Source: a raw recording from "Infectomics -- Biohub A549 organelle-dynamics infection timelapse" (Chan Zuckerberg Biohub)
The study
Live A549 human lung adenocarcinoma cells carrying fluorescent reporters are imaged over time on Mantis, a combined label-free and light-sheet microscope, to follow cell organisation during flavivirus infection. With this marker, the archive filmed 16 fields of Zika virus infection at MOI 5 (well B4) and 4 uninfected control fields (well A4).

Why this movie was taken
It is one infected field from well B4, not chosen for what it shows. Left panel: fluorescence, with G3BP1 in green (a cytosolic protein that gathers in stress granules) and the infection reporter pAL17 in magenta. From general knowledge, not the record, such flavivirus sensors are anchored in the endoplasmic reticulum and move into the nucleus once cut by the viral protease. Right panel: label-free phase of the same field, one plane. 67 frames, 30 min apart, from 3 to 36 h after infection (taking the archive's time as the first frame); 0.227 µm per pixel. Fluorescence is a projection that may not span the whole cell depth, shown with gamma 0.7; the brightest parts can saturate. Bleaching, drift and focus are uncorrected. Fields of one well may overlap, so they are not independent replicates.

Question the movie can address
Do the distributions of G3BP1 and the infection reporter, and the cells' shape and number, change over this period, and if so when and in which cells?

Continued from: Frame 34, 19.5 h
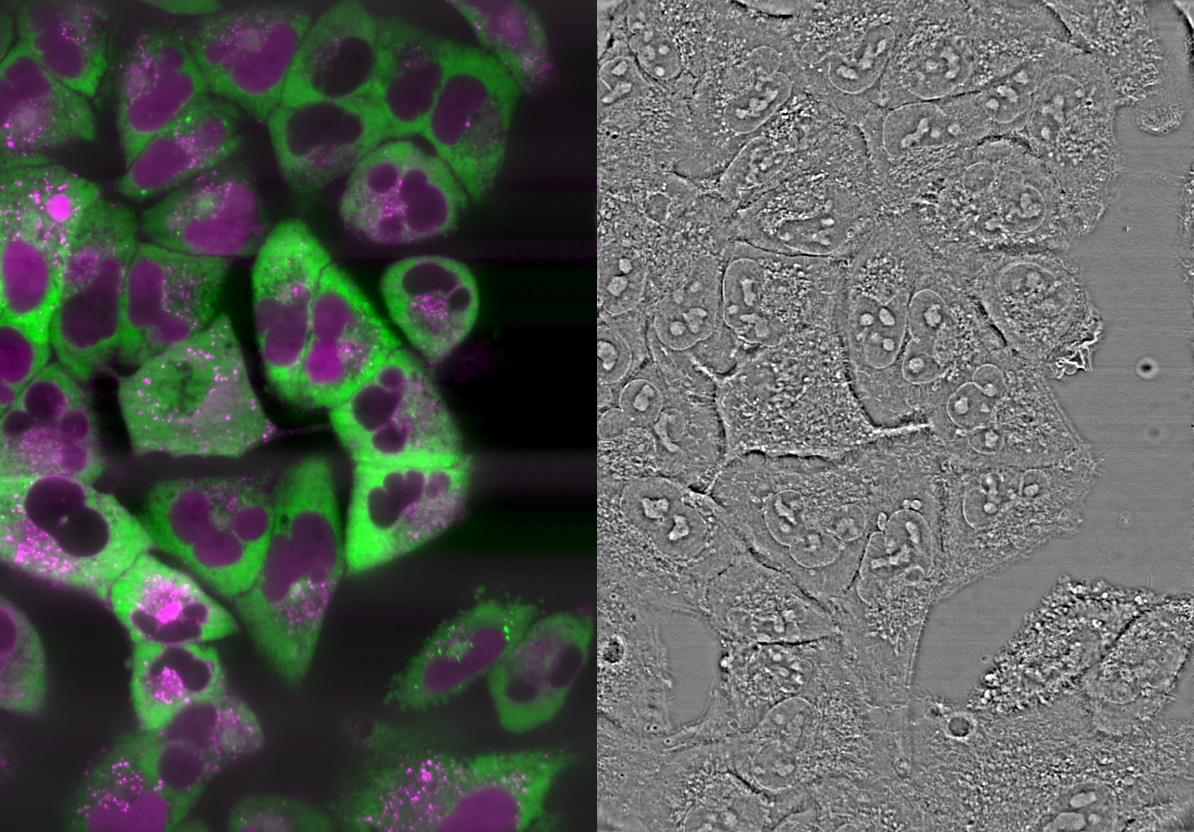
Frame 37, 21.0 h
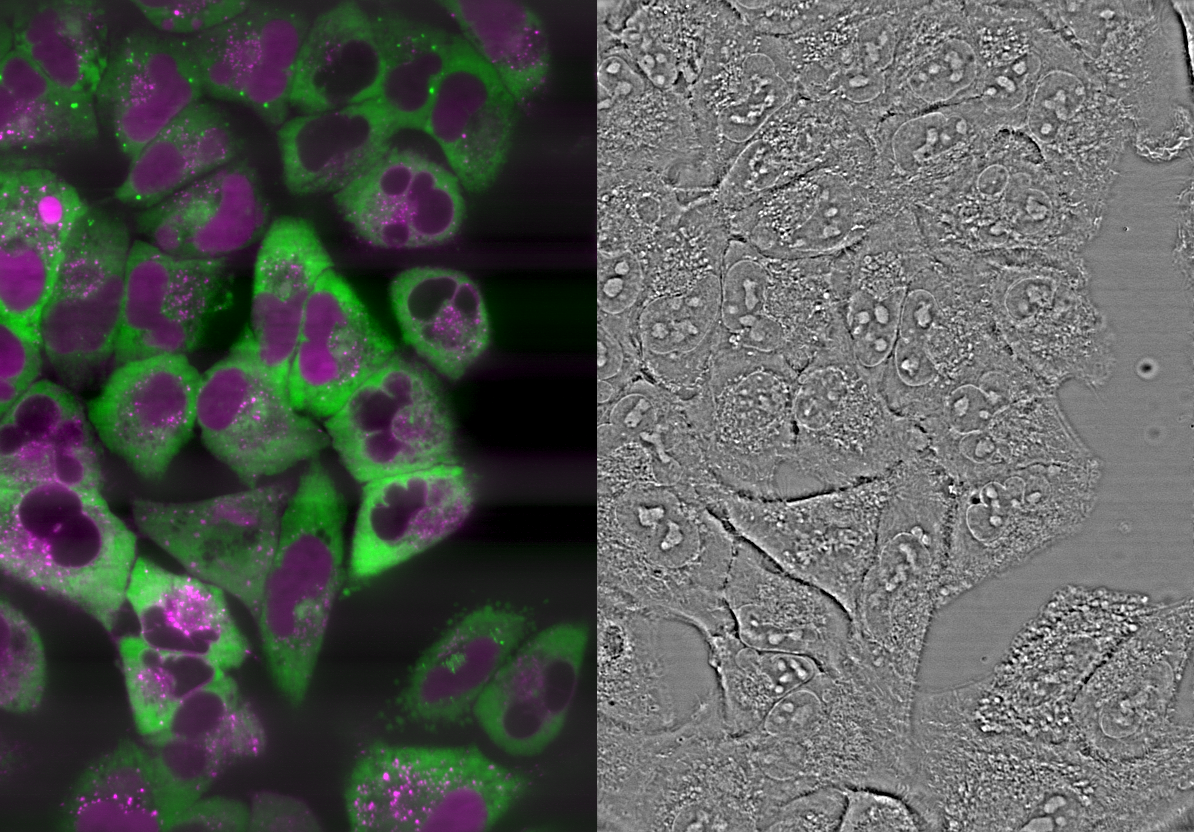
The large central cell completes its division, and its daughters quickly rebuild a nuclear reporter pool. By 20.0 h it has contracted, and a dark chromosome mass lies beside a G3BP1-filled zone, probably an anaphase spindle region. Two daughters have small G3BP1-free nuclei by 20.5 h; these enlarge and gain reporter by 21.0 h while the cells respread. This fits soluble reporter re-imported after the envelope re-forms, as expected of a cleaved, nucleus-targeted fragment, but does not prove viral cleavage.

The triangular cell below follows. Its lobed nucleus is intact and reporter-positive at 20.5 h; by 21.0 h reporter has dispersed, G3BP1 has entered and the cell's edges have pulled in, indicating probable mitotic entry.

Sparse bright G3BP1 foci become more evident in several upper-island cells from 20.0 h. They could be early stress granules, but they are few, cytoplasmic G3BP1 remains largely diffuse, and vesicles or surface debris are possible. The free-edge pair's nuclei remain dark.

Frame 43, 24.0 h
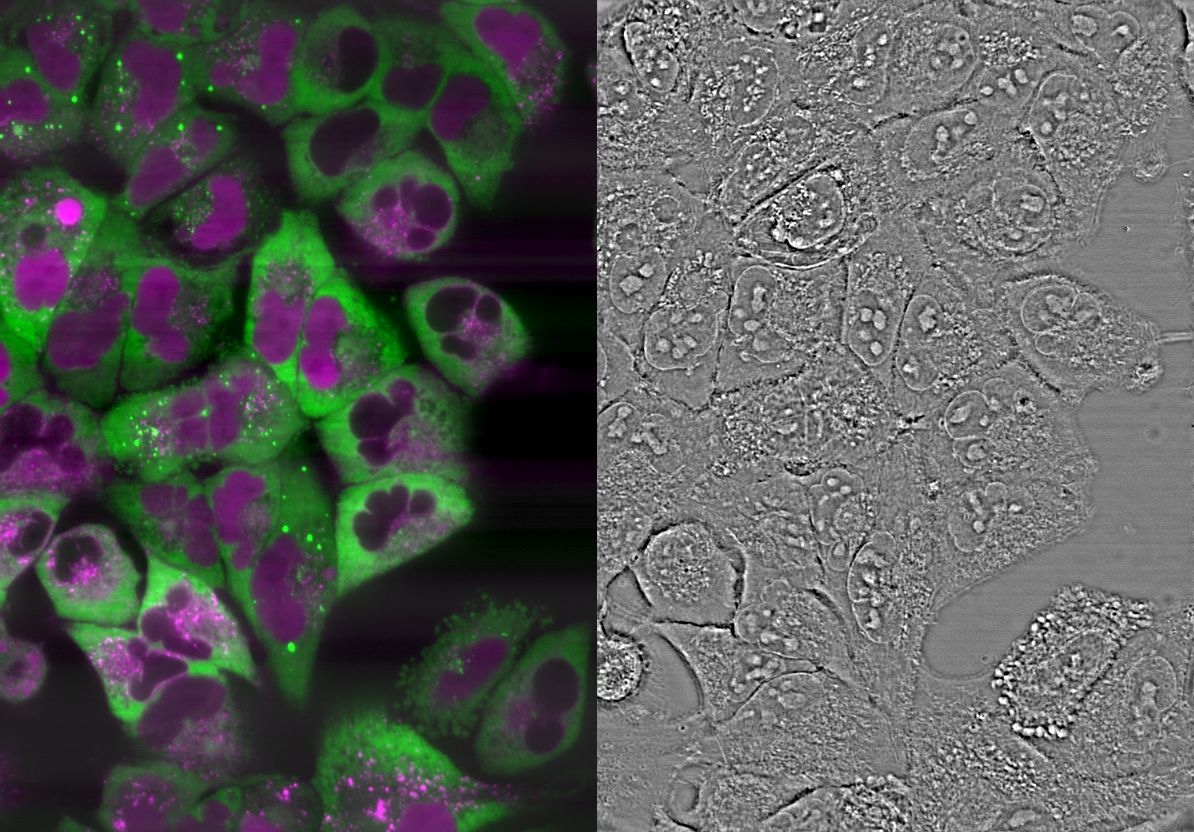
Two states are separating within the island: cells with reporter-positive nuclei now often form G3BP1 foci, while most dark-nucleus cells keep diffuse G3BP1. Foci appear in the recently divided central daughters by 21.5 h, multiply by 22.0 h, and persist in the elongated cell below them from 22.0 h. Uninfected fields gain no such foci, which strengthens the case for stress granules in infected cells, although G3BP1 aggregates remain possible. The link is not strict: one dim-nucleus cell of the upper island carries foci around 20-22 h and has lost them by 23.0-23.5 h, so some foci are reversible.

The triangular cell's suspected mitosis is confirmed: it cleaves at 21.5 h and its daughters have reporter-positive nuclei by 22.0 h. By contrast, the large dark-nucleus cell at the lower left loses its nuclear barrier by 23.0 h and has two daughters with dark nuclei at 24.0 h. Division alone therefore does not load nuclei with reporter.

The central daughters draw together from 22.0 h, with adjoining nuclei, seemingly continuous cytoplasm and a blebbing rim. Cytokinesis may have regressed, but tight apposition or fusion is possible. Around the cell with the crescent nucleus a smooth, G3BP1-poor space opens from 22.0 h and foci gather by 24.0 h; this could be a swelling vacuole or retraction within its old outline, and the cell survives.

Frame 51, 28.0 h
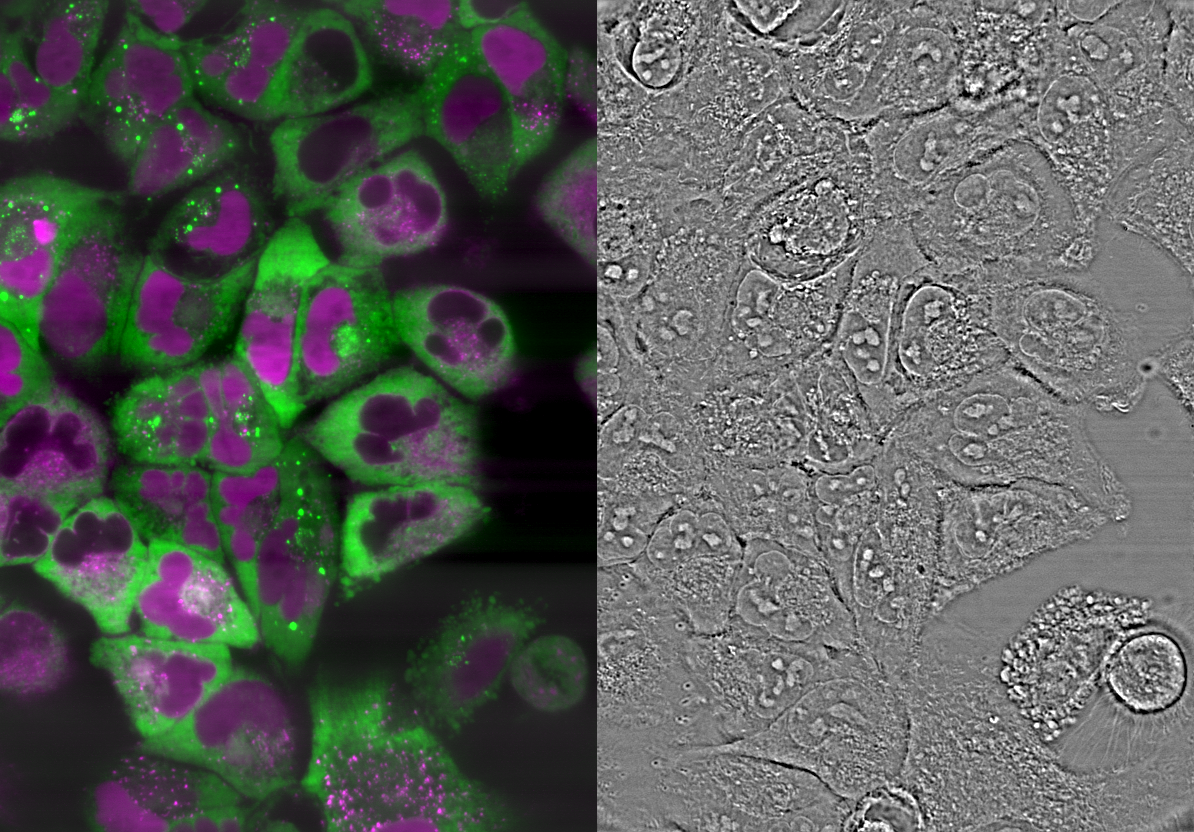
Nuclear reporter entry spreads to cells that were dark, without division being needed. The reporter-rich cell in the lower island keeps an intact, lobed nucleus as reporter fills it between about 25.5 and 28.0 h, and its neighbour below follows. Cytoplasmic puncta give way to juxtanuclear haze in the first cell. This fits progressive cleavage releasing membrane-held sensor, though leakage remains possible; the free-edge pair and other neighbours stay dark.

G3BP1 foci also spread: the right cell of the bright central pair gains them abruptly at 25.0 h, having had none 30 min before, and by 28.0 h they cluster in its nuclear indentation. Such centrosome-side gathering could be granule transport or aggregate collection. The central daughters keep foci and tightly packed nuclei, supporting failed separation or fusion.

One upper-island cell collapses into blebs at 24.5 h as neighbours close in, probably the first clear death. Its nucleus had stayed dim in reporter, and the foci it carried around 20-22 h had already dispersed. The contracted crescent-nucleus cell survives. The smoother detached cell rounds abruptly by 28.0 h and loses its G3BP1-free nucleus, leaving retraction fibres; mitosis is likely but unproven.

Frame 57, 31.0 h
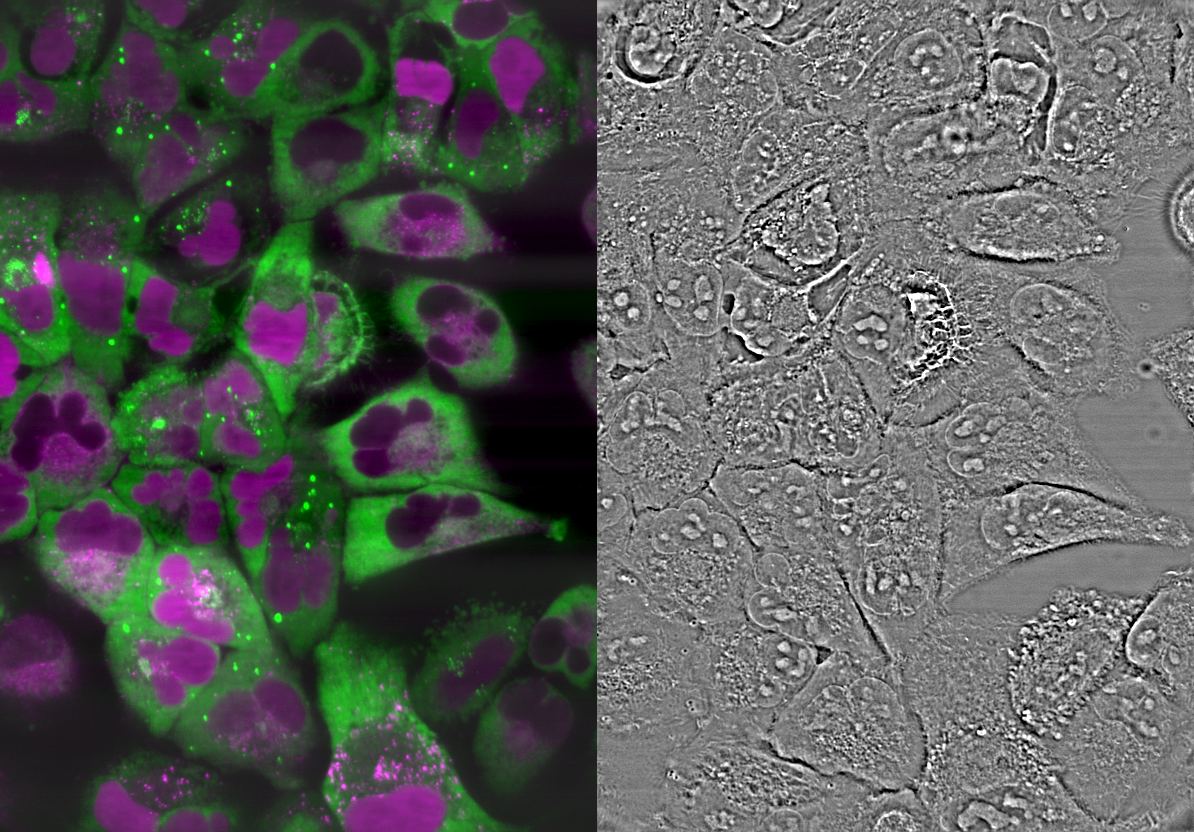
Cell death now reaches a cell with a probable protease readout: the right cell of the bright central pair, which had a reporter-filled nucleus and clustered G3BP1 foci, frays at its rim by 30.5 h and collapses by 31.0 h. It leaves a spiky, high-contrast remnant and loses most of its nuclear reporter, probably because its membranes ruptured. Infection could cause this, but the mode of death is unresolved. Its partner survives.

A second kind of damage appears near the site of the first death: from 30.5 h a cell with one of the most reporter-filled nuclei opens a large, smooth space that excludes G3BP1 and reporter beside its nucleus, probably a vacuole. Zika swells the endoplasmic reticulum into large vacuoles in other work (PMC6971992), and uninfected fields here show none.

Reporter entry keeps spreading. The lower-island cell with a large lobed nucleus changes gradually from dark to reporter-positive without dividing; the free-edge pair still looks dark, although its upper nucleus has begun to brighten slightly. G3BP1 foci appear in the adjoining reporter-positive cells from about 29.0 h, including a juxtanuclear cluster by 30.0-30.5 h. Borders between these cells fade and their G3BP1 levels even out by 31.0 h, so fusion is possible, though overlap could look similar.

The rounded detached cell did divide: two daughters appear by 29.0 h and respread with intact nuclei.

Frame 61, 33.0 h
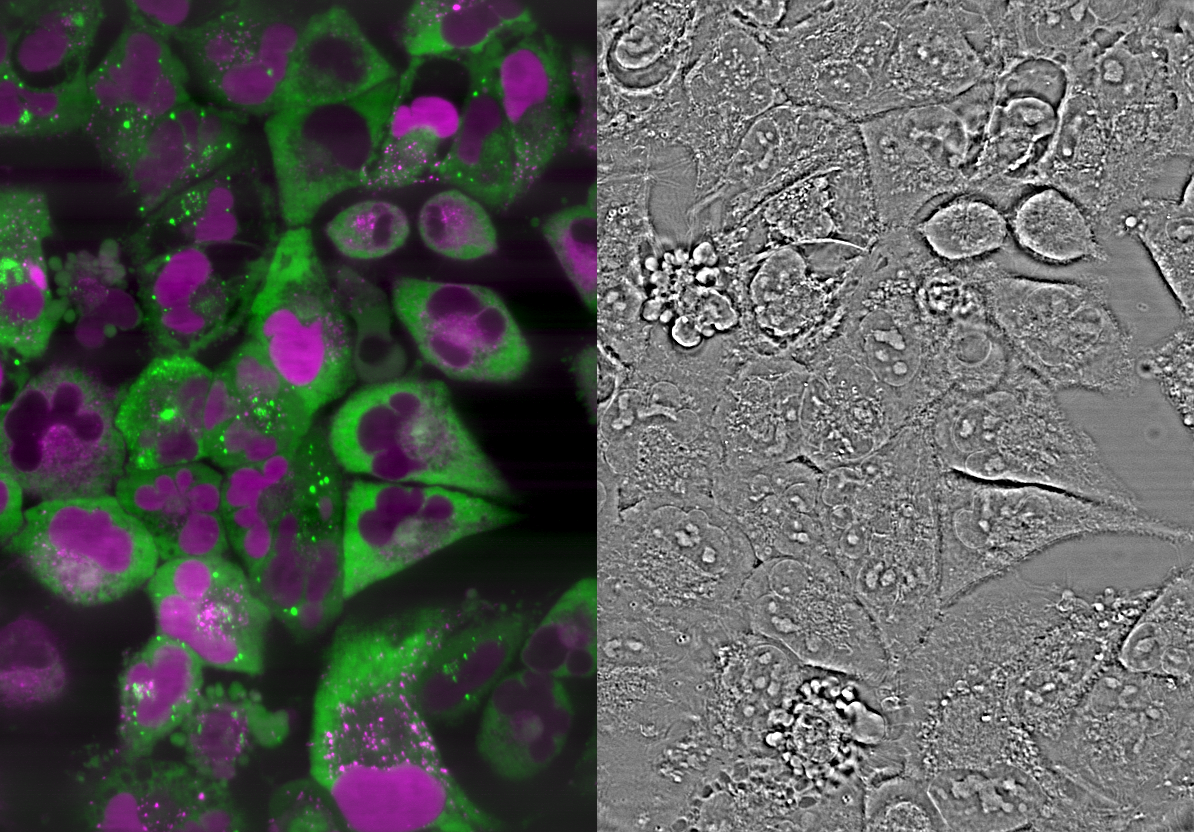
Cell death is now accelerating among cells with probable protease readout. Between 32.5 and 33.0 h, two separate reporter-positive cells, one at the upper left and one in the lower island, collapse into clusters of rounded blebs that still hold some G3BP1, and their nuclei shrink and dim. This resembles apoptosis, which Zika can trigger in other work, but without a death marker the mode is unproven. Both cells had few G3BP1 foci, whereas several focus-rich neighbours survive, so foci do not simply predict imminent death.

Vacuolation spreads as a separate change. A cell at the lower edge fills with a foam of round vacuoles from 31.5 h, the upper-island vacuole persists, and the cell below the crescent nucleus becomes ringed by clear spaces crossed by thin strands, which could be vacuoles or retraction. All three have reporter-positive nuclei.

Division continues in parallel: the spindle-shaped cell at the free edge rounds by 32.0 h, shows a dark chromosome bar at 32.5 h and is two daughters by 33.0 h.

The lower-island cell that died left its neighbours intact and separately bounded, so the fusion I suggested there is unlikely. The central daughters also show a border from 32.0 h and unequal G3BP1 texture, weakening failed separation. The lower-left cell with juxtanuclear haze blebs at 32.0-32.5 h, then smooths and survives. The free-edge pair's nuclei remain dimmer than their neighbours' but are slowly gaining reporter.

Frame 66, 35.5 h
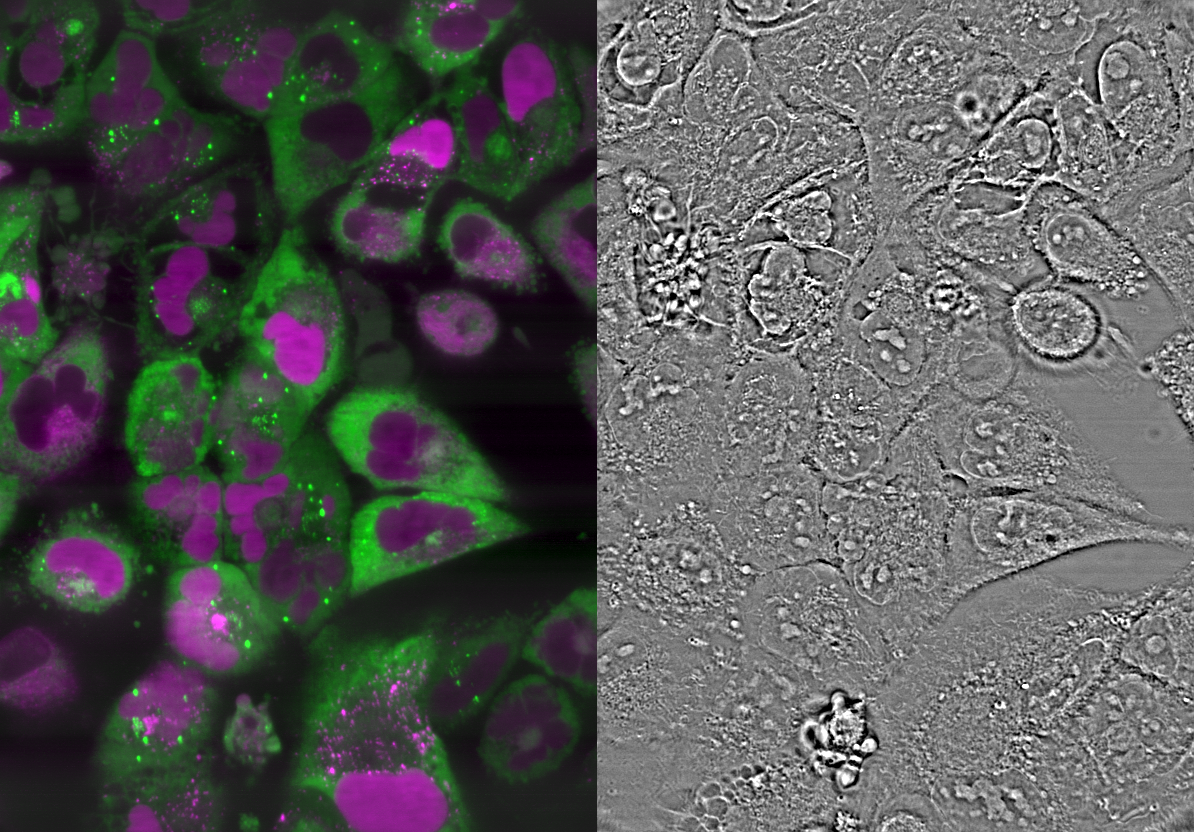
The infected island now holds cells in several states at once, and its last dark cells begin to respond. In the free-edge pair both lobed nuclei gain reporter steadily, about 1.5-fold between 33.0 and 35.5 h, reaching a level like that of the first nuclei to fill; the lower cell also shows small G3BP1 foci at its nuclear border from 34.5 h that persist. Protease activity and stress granules may thus be arriving late here. By contrast, the topmost of the early-divided daughters forms clear foci from 34.0 h while its nucleus stays dark. It has little reporter anywhere, so a dark nucleus there does not exclude infection.

The two cells that collapsed by 33.0 h keep breaking down: the lower one sheds its G3BP1-containing blebs and shrinks to a compact remnant by 35.5 h, and the upper-left one becomes a dim, spiky residue. This progressive fragmentation fits apoptosis, still unproven.

The lower-left cell with juxtanuclear haze contracts at 34.0 h amid a halo of G3BP1 fragments, partly recovers, then is small and rounded again, keeping its reporter-filled nucleus. Below it, one cell gathers reporter puncta into a compact body by 34.0-34.5 h, and the next cell's nuclear outline blurs, suggesting leakage or overlap.

Proliferation continues: the free-edge daughters respread with G3BP1-free nuclei, and the angular cell beneath them loses its nuclear boundary by 34.5-35.0 h and rounds, probably in mitosis.

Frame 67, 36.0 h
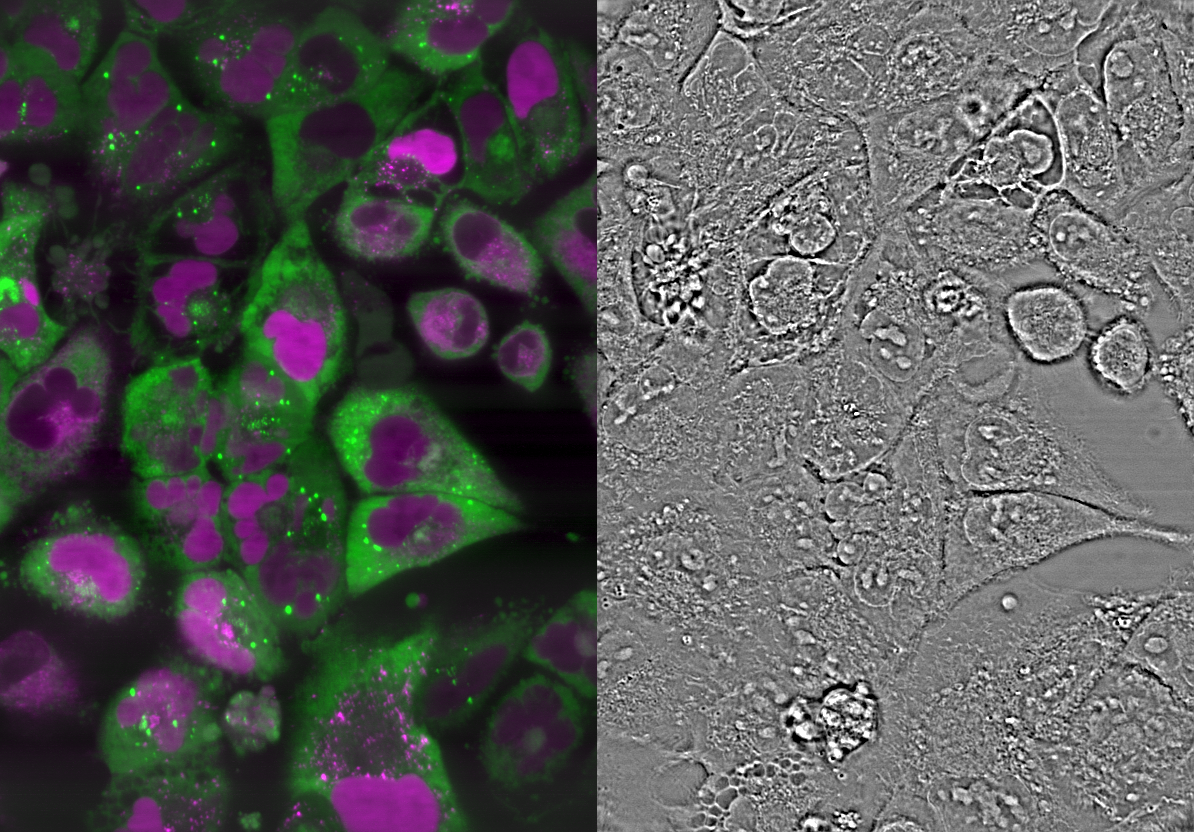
The free-edge pair now mounts a probable stress-granule response. In the upper cell many small G3BP1 foci appear within 30 min, where G3BP1 had been almost smooth; in the lower cell, foci present since 34.5 h become larger and brighter. Such rapid assembly fits stalled translation driving condensation. The upper cell's foci rest on one frame and a small focus change could sharpen them, but the lower cell's persistence argues against a pure focus effect. Both nuclei had already gained reporter before this, so the pair repeats the order seen in several other cells: reporter entry first, foci later. The topmost early-divided daughter still combines foci with a dark nucleus, as might happen with little sensor, early infection or stress signals from neighbours.

The angular cell's suspected mitosis is supported: two small rounded cells now sit where there was one, with G3BP1-poor nuclear areas returning. They look unequal, perhaps because they are tilted in the projection.

The lower-left juxtanuclear-haze cell broadens again and keeps its reporter-filled nucleus, so it survives another contraction. At 36 h, nuclear reporter, G3BP1 foci, large vacuoles, death and division coexist asynchronously. Uninfected fields of this experiment show the division and occasional dead cells but not the first three, which therefore go with infection rather than with time in culture.

